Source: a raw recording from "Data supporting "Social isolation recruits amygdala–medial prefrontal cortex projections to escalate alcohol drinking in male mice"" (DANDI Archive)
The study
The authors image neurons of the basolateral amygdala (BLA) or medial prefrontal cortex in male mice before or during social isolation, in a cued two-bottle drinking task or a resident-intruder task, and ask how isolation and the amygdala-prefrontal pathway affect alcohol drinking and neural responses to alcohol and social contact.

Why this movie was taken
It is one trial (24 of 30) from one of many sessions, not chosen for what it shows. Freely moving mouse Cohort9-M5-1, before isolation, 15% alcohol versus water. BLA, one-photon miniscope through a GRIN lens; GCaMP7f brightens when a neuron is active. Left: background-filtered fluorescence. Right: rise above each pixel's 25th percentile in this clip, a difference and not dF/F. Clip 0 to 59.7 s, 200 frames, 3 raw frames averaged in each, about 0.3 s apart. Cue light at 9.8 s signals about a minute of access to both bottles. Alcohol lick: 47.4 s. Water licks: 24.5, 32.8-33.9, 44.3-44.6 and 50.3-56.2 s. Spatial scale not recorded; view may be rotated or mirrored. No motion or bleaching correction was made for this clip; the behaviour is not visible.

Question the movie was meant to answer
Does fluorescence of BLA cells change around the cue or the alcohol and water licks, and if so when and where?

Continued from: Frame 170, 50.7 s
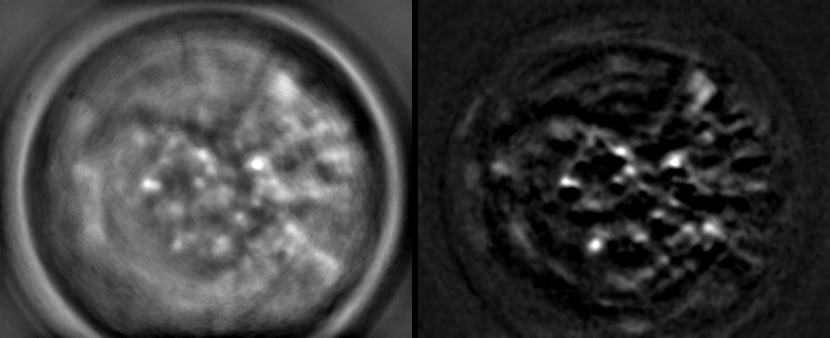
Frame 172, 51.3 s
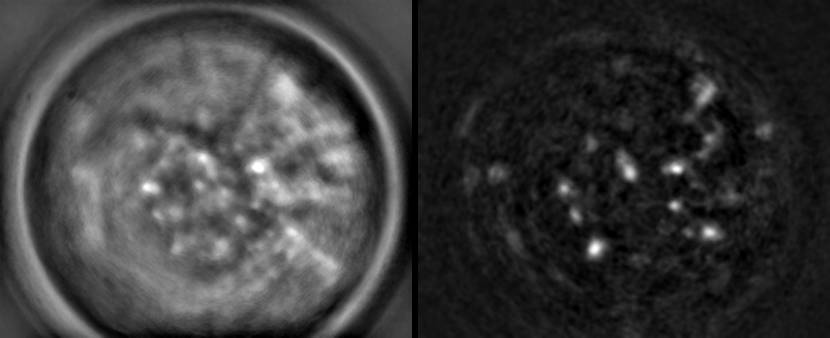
About a second into the fourth water bout, a small, selective set of neurons carries raised calcium, without a population-wide response. The tissue comes nearly to rest by 51.0 s although the bout has started, so the earlier jolt was probably a head or body movement rather than an unavoidable result of licking.

The low central neuron remains the strongest but is past its 49.5 s peak, so this is calcium left from activity that began before the bout. One low streak-side soma also stays bright at rest; its rise started at about 49.5 s, before the licks, so it is better linked to approach than to water contact. Its neighbours largely fade, so displacement had inflated them. A faint cell between the far-side soma and the low central neuron rises sharply from 51.0 s, after the licks began. It is the neuron that fired at 3.3, 21, 32 and 38 s outside lick bouts, so this timing may be chance. The small cell below the post-lick neuron is clearer at rest but is not brightening anew.

The upper central soma's apparent recovery was mostly displacement: it fades at rest while its lower neighbour stays bright. The far-side soma keeps only a weaker signal.

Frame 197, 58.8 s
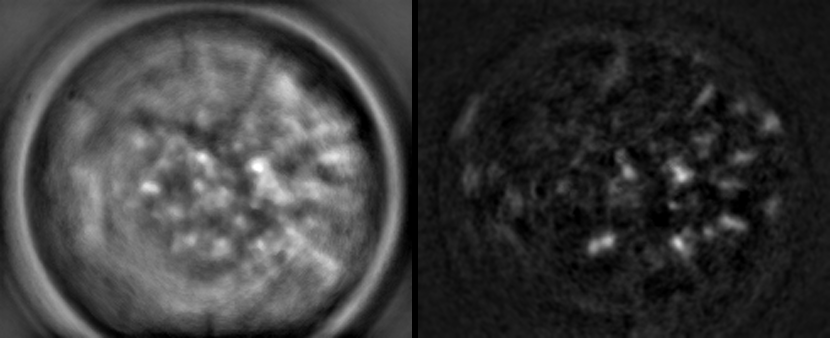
Activity turns over within the set during and just after the long water bout (50.3-56.2 s), still without a population-wide response. The low central neuron stays raised through 53.7 s, while an immediate neighbour rises sharply from about 55.3 s and becomes the brighter of the two by 56.4 s, when the tissue is nearly still. The pair then dims by 58.8 s. The neighbour starts within the last second of the bout, so prolonged drinking, its end or withdrawal could all fit. It is the neuron that also rose near 5, 18, 34 and 43 s, mostly without licks, so it is not tied to water.

The low streak-side soma fades while licking continues. An elongated signal just outward of it grows from about 55 s, is clear by 56.4 s and persists. A spot near the far lens edge also rises at about 55.5 s. The small cell below the post-lick neuron fades gradually, and the broad upper-edge signal shrinks.

The post-lick neuron keeps fading through the bout; its 55.2 and 57.6 s flares accompany displacement. By 58.8 s, with the tissue nearly at rest, its adjoining neuron and a different low streak-side soma are rising from about 58.2 s, two seconds after the last lick.

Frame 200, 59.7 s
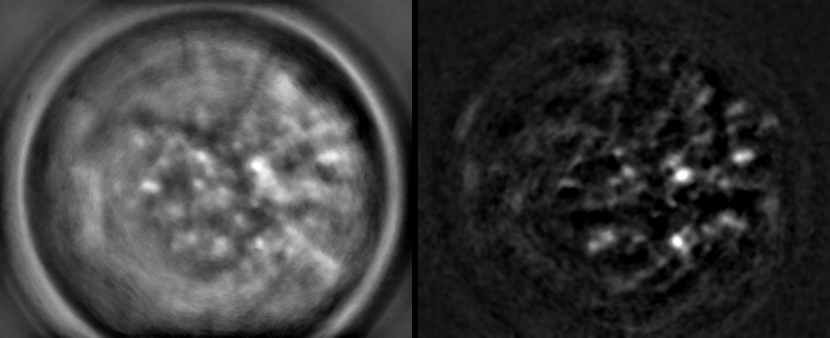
The neuron adjoining the post-lick cell and a low streak-side soma gain calcium more than two seconds after the last water lick at 56.2 s. Both strengthen steadily from 58.2 to 59.4 s, when the surrounding motion texture is fairly low, and stay compact and bright at 59.7 s, so renewed firing is likely. The bright spot lies to the outer, lower side of the post-lick soma, which itself stays only slightly above reference. An outer streak-side signal also climbs steadily, while the low central pair keeps fading as its calcium clears.

The post-lick cell therefore rose around the first and third water bouts, starting at or before the first lick of each, and not at the second or fourth. It does not simply report water contact; approach, expectation or spontaneous firing fit too. Across this trial, small, changing groups of neurons were active at staggered times, with the densest cluster of onsets near 36.5 to 39 s, away from any cue or lick. No secure population-wide response to cue, alcohol or water appears. Most signals fell by half over several seconds, at a rate that recurred in the same cell, so slow fading mainly reflects that cell's calcium clearance or indicator and is weak evidence for sustained firing. Apparent preferences need repeated trials.

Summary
The basolateral amygdala contains mainly glutamatergic projection neurons, restrained by interneurons; other work shows that they assign value to cues and outcomes. Firing admits calcium, which brightens GCaMP7f. In this trial small sets of neurons took turns, rising over about one to five seconds and fading by half over a median of about 5 s. Several were bright at 0.0 s, and others rose after a tissue jolt at 4.8 s, before the cue at 9.8 s. A lens-edge cell rose from about 12 s, peaking near 14 s. Two neurons dimmed gradually until about 24 s and were raised by 26.1 s: the one nearer the radial streaks began at or just before the first water lick, the upper central soma just after it. The former did not rise at the second bout, rose from 43.5 s before the third, and did not rise at the fourth. About ten neurons began to brighten between 36.5 and 39 s, the densest cluster, without cue or lick. A low central neuron rose at 48.6 s, after the alcohol lick. Tissue jolts, notably at 4.8, 33.0 and 44.7 s, imitated population activity.

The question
The movie answers partly. Individual cells do change near these events, but no secure population-wide response appears, and onsets are no denser just after cue or licks than elsewhere. The cue's best candidate is the far lens-edge cell, about two seconds later (12.0-14.7 s), but it rose again from 46.5 s without a cue. For water, the post-lick cell rose around the first and third bouts only, starting at or before the first lick; the upper central soma rose around the first three, before the second and after the first and third. A small cell below the post-lick neuron rose within half a second of the third bout, but also at 21 s. For alcohol, the low central neuron is the best candidate (48.6-49.5 s), with no other clear rise in this clip. One alcohol lick and hidden behaviour prevent attribution to taste, licking or expectation.

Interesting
1. About ten neurons brightened within 2.5 s near 37-39 s, between water bouts. A shared input or a change in movement or motivation could recruit them. Confidence is moderate that the cluster is real, as it is somewhat denser than random timing would usually give, and low about its cause. Test by aligning behavioural video and population onsets across trials.

2. Most signals faded over seconds, and repeated events in one cell faded at similar rates while cells differed. This points to calcium clearance or indicator level in each cell rather than persistent firing; long rises, as in the upper central soma's lower neighbour (38-43.5 s), are better evidence of continued firing. Confidence is moderate. Test with electrophysiology and deconvolution.

3. The neuron next to the low central cell rose near 5, 18, 34, 43 and 55.5 s, sometimes near licks and sometimes not. An apparent response after the second bout could therefore be one of many spontaneous or movement-related events. I am fairly confident of the recurrence. Test by shuffling lick times against its activity over all 30 trials.

